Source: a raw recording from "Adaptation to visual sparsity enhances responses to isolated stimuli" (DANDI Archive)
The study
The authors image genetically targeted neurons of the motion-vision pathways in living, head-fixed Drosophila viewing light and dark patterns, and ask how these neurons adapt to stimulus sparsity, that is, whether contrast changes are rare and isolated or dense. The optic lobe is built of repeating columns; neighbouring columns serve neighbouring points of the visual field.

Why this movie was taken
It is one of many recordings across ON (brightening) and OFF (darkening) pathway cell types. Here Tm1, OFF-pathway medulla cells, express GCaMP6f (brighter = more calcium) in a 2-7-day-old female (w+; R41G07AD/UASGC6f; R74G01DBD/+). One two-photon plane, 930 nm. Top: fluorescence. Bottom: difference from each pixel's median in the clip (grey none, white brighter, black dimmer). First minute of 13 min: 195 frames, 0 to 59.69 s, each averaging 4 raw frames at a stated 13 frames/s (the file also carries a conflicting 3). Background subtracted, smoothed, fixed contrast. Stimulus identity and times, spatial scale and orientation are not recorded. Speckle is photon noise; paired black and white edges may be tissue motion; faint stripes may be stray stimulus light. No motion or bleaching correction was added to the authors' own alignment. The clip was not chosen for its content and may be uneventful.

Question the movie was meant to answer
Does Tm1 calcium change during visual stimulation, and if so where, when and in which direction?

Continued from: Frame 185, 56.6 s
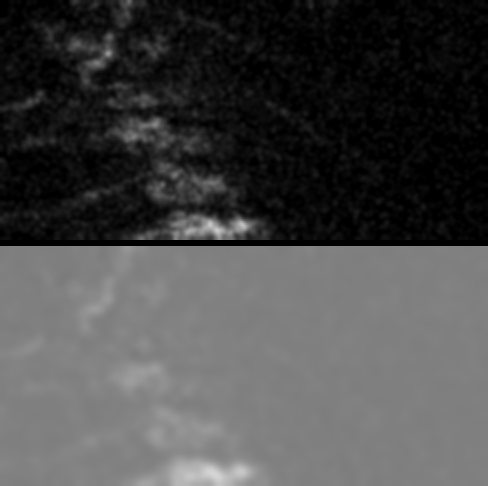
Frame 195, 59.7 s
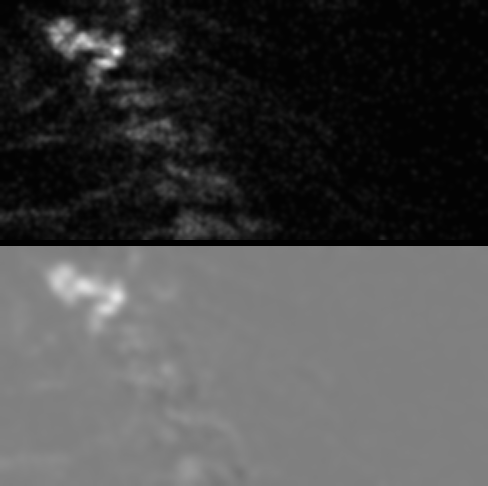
The Tm1 columns finish the fourth wave without settling to rest: calcium rises again in separate columns, with no single sweep. The edge cluster has fallen back by 57.2 s and stays low. By 57.5 s a rounded far-end clump is intensely bright while part of the edge cluster's neighbour flares and the clumps between are only modestly raised. One middle clump then stands out at 58.8–59.1 s, and by 59.7 s only the far end is strongly active. The second fly's Tm1 cells also rise again near 58 s, so this too may be driven by the stimulus.

The rounded clump is the one that dominated the earlier two-second rhythm. It now stays high for nearly 2 s, longer than in any of those rounds, so its cell was probably driven repeatedly or for longer. As it dims, the adjoining arbor takes over, suggesting neighbouring columns with different timing. The beaded neurite brightens at 58.2 s with the inner spots of the neighbour clump, after its outer part peaked, which favours more than one cell in that clump, although focus shifts could contribute.

Over this minute Tm1 responses are mainly calcium rises, in a regular rhythm, in ordered waves or in local transients, consistent with darkening but not tied to a recorded stimulus.

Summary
Tm1 neurons relay darkening signals, one cell per column. From other work, lamina cells such as L2 feed Tm1 (PMC4496578), and Tm1 is a cholinergic input to T5 (PMC6338461), where OFF direction selectivity first arises (PMC6917495). GCaMP6f here reports calcium entry during that drive.

The labelled columns rested near median (0–4.6 s, 23–26 s, 54.8 s) and fired three kinds of calcium rise. First came seven rounds about 2.05 s apart, from 4.9 to about 19 s, shared by the whole band but strongest and latest in the far-end cluster. Four ordered waves then crossed the band in about 0.7–0.9 s each. Those at 26.8–27.7 and 55.4–56.3 s ran from the far end to the cut-off end, and those at 38.5–39.4 and 45.8–46.8 s ran in reverse. Local transients filled the gaps, for example at 36.3, 38.2, 44.0 and 50.8 s, and weaker second rises trailed the first two waves (28.0–28.6, 39.7–40.3 s). Calcium fell behind each front within a fraction of a second, and axon-like neurites lit with particular clumps. At 57.5–59.7 s separate columns were active again without a sweep. Edges or bars crossing neighbouring points of view probably caused the waves.

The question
The movie answers it largely, with help from other flies. Tm1 calcium clearly changes. A second fly's Tm1 cells show seven rounds and four waves at nearly the same times, with the same reversals of order, and two flies with labelled L5 lamina cells also show seven rounds and four large responses within about a second of these. One further Tm1 recording does not follow this schedule. So the rhythm and waves are very probably visually driven, although the stimulus itself is not recorded.

The changes lie in the band's clumps, presumably columnar arbors or terminals, and in neurites beside it. They are mainly rises above median followed by returns; dips are shallow and look like rest (0.0, 54.8 s). Such in-place rises favour calcium over drift, although outlines shift somewhat. Polarity cannot be settled: the L5 (ON-pathway) rounds come roughly 0.6–1.5 s before the Tm1 rounds, as light-dark alternation would give, but each recording may start at a slightly different moment. No steady decline appears across the seven rounds, but the far-end peaks exceed the display range, and adaptation to sparsity cannot be judged.

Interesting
1. Waves cross the same columns both ways at similar speed, in two flies. This suggests that Tm1 passes on the order of visual events without direction preference. I am confident of the order and now fairly confident of a visual cause. L5 cells respond at similar times, so each sweep may contain both bright and dark edges, as a moving bar would. Aligning to the stimulus log and changing edge speed and polarity would test this.

2. During the shared rhythm, columns differ: the far-end cluster peaks about 0.6 s after the cut-off clumps, and one middle clump responds strongly in some rounds and weakly in others (9.2, 11.7 s). A drifting pattern, different receptive fields or slower decay in the large cluster could explain this. I am unsure. Mapping each column's receptive field would decide.

3. Particular neurites brighten with particular clumps, and one clump's parts peak at different times (57.5–58.5 s). One thin neurite follows the first middle clump (38.2, 50.5–50.8 s) but not the far-end arbor (44.0 s). Neurites may be single cells' axons, and that clump may hold several cells. I am moderately confident of the first, less of the second. Sparse labelling with faster imaging would test both.

4. A linear process off the band appears around every wave and weakly in the rhythm, but with different lags relative to the far end (27.4, 39.4, 47.1, 55.4 s). It could belong to a cell viewing another point, or enter focus through stimulus-locked movement. I favour calcium. A calcium-insensitive second fluorophore would decide.

